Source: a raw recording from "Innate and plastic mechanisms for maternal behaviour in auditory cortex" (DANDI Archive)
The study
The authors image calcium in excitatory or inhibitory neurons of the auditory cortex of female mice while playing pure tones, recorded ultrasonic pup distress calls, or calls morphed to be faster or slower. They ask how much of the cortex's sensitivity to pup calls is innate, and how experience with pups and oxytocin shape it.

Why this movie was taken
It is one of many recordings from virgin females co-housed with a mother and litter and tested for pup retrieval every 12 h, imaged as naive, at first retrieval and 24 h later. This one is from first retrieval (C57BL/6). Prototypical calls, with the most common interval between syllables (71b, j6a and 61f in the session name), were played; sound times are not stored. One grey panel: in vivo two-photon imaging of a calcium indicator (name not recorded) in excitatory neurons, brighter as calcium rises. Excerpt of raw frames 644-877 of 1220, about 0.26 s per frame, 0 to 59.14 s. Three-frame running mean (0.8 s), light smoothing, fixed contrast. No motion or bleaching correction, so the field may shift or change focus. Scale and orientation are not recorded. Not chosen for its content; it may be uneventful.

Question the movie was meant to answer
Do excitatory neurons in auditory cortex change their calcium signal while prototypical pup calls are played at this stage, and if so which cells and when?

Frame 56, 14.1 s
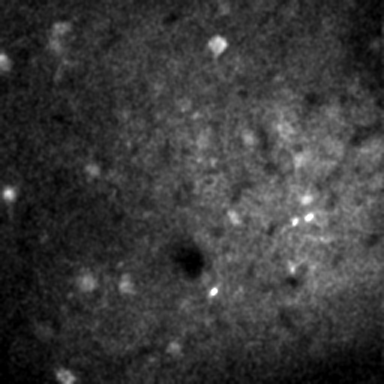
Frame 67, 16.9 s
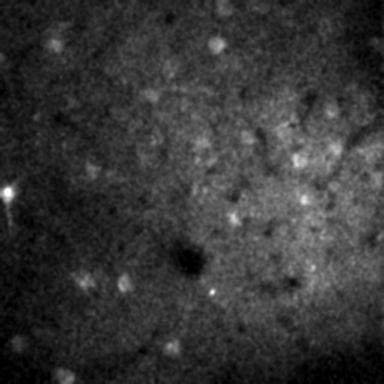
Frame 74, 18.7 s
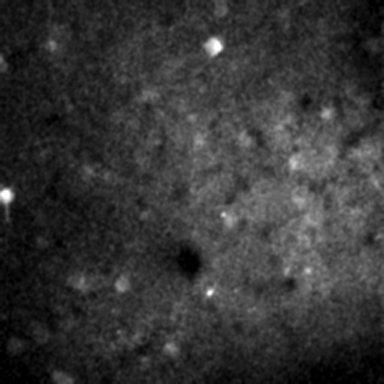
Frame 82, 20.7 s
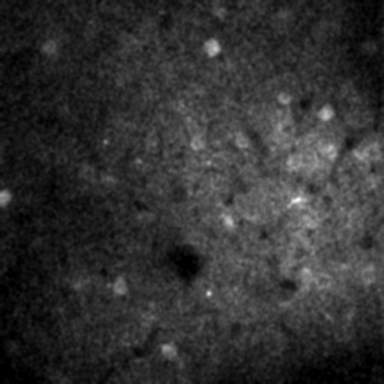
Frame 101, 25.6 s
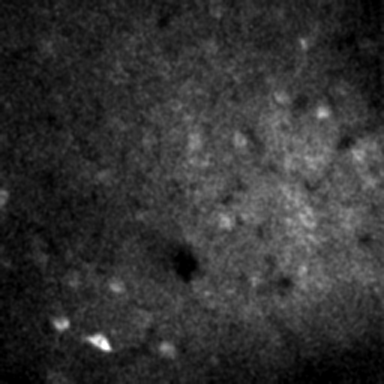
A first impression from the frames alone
One tiny process lights up in almost every shared event. Seen: after allowing by eye for the tissue shift, a compact spot lies at about the same anatomical place at 13.3 to 15.1, 23.6, 28.7 to 30.0, 33.0, 37.1 and 45.1 to 45.6 s. Its companion spot at 14 s does not match its companion at 23 and 45 s. The notes treat these as separate processes. Inference: one dendrite or axon cut across may be a reliable participant while its neighbours change, which suggests a strongly driven branch or a passing axon from an active cell. It appears in both tissue positions, so a single depth does not explain it.

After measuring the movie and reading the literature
Two tiny spots that usually flash together
A tiny spot said to join almost every burst of activity with changing partners instead flashes with one fixed neighbour in most of its clear events, probably because both are slices through one nerve cell's dendrites, while one flash near 14 seconds probably belongs to a different, overlapping structure.

The needed decisive test, a depth stack, cannot be run, and sound times are absent. What follows concerns one pair of structures in one mouse.

The first reader saw a spot light up in almost every shared event while its neighbours changed. The spot is real, but both parts of that description need correcting. Of eight moments when two or more local structures were active together, the spot clearly joined four (14, 23, 37 and 45 s), with weaker rises at three others. One of these, at 33 s, falls at the onset of the largest local event, though the spot fades before the somata dim.

Its neighbour is mostly fixed. A second segment 28 px away brightens at 23, 37 and 45 s. Across three movies of the same field, 9 of 12 spot peaks and 9 of 11 companion peaks are shared at 3 SD; the largest unmatched spot peak is the one at 14 s. Correlation is 0.88 here, 0.90 in another first-retrieval recording and 0.92 in a tone recording 24 h after first retrieval. A ring of positions at equal distance gives at most 0.34 outside the companion's direction.

The 14 s event is probably a different process. Its spot is tilted otherwise, lies 1.3 px below the weak spot at 30 and 33 s in nearly the same tissue position, and fires with another partner. Factorisation separates the two ensembles at three ranks, and their correlation maps light different places. Against this, the 14 s shape still matches the 45 s spot at 0.84 when freely shifted, and the spot's position does drift with tissue shift, so one oblique process seen at two depths remains possible.

Processing did not create the coupling. It survives motion regression, keeping every third frame, and a recording that moved only about 2 px. Single-plane imaging cannot separate overlapping processes in depth.

The simplest biology, inferred and not seen, is that the spot and companion are cuts through one neuron's dendrites. Joining lines and shared correlation maps support this. Two separate neurons driven together are not excluded.

Such coupling is known: sister branches of one layer 5 neuron correlate at 0.92 in visual cortex (PMC6974354), and traced branches in auditory cortex behave alike (PMC9233502). Nothing new in kind remains. The source paper could not be read; its record does not mention dendrites.

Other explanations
1. First reader: one reliable process in almost every shared event, neighbours changing. Against: L clears 3 SD in 4 of 8 shared moments, and Rr accompanies 3 of 4 L peaks in this movie. For: weak rises at three further moments. About 0.08.
2. The 14 s spot is the same process cut at another depth. For: L's x position drifts with tissue shift (289 to 291 px), and the freely shifted shape matches at r=0.84. Against: the 30/33 s spot at nearly the same tissue position is 1.3 px higher with double the Rr/L ratio, and the partner set differs. About 0.28.
3. L and Rr are different neurons or axons driven together. Cannot be excluded without tracing. Against: shared correlation map and joining lines, and coupling with calls and with tones. About 0.16.
4. Motion or focus. Against: L to x-shift r=-0.42, coupling survives motion regression and holds in rec_15980961, which moved about 2 px. About 0.02. Focus change may still dim both spots in the shifted position, so weak far-position events are uncertain.
5. Neuropil contamination. Against: L-neuropil r is 0.00 without 14 s. For: with 14 s and motion regressed it is 0.48. About 0.02.

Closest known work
Nearest: PMC6974354 (opened, passages): apical tuft branches of one layer 5 neuron in V1 correlate at r=0.92 (25 fields, 14 neurons). Same: co-active cuts with a similar coefficient. Differs: identified neurons, V1, sparse label. 
PMC9233502 (opened, passages): in mouse auditory cortex, layer 2/3 tuft dendrites traced to one soma have similar activity (0.69-0.74), with occasional single-branch events. Differs: anaesthetised, fear conditioning.
PMC6821494 (opened, passages): most dendritic transients in motor cortex coincide with global events.
PMC6664352 (opened, passages): review of interpreting calcium signals in somata, axons and dendrites.
PMC8387235 (opened, passages): photometry and single units, not dendrites.
PMC7318612 (search abstract only): axial-motion artefacts.
What is left as new: nothing in kind; only that this particular pair can be found again across sessions in this mouse.

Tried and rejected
First registration scripts failed (argument error) or returned nothing; replaced by windowed correlation.
Neuropil rhythm as stand-in for sound timing: peak near 5 s holds about 4% of power, unusable.
Generic search for correlated distant small spots in six movies: fractions 0.18 (main), 0.39, 0.18, 0.14, 0.14, 0.23. Above the shuffle maximum in four; not in rec_15981081 or rec_15981099. Not evidence of generality.
Spot at (326,240): joins at 23 and 37 s, not 45 s; r with L is 0.33, -0.08 and 0.49 in three movies; separate NMF component. Not part of the pair.
My first draft said L stays at baseline through the large 34 s event; a check shows a weak rise at its onset (33.0 s), so this was narrowed.
Averaging, smoothing, excerpting: keeping every third frame leaves r at 0.83-0.86, 0.90 and 0.92-0.93, so the running mean does not make the coupling. Smoothing of 0.9 px cannot link spots 28 px apart, and the ring test agrees. Projection is not involved, but a single plane cannot separate overlapping processes in depth. The 59 s excerpts limit the counts.

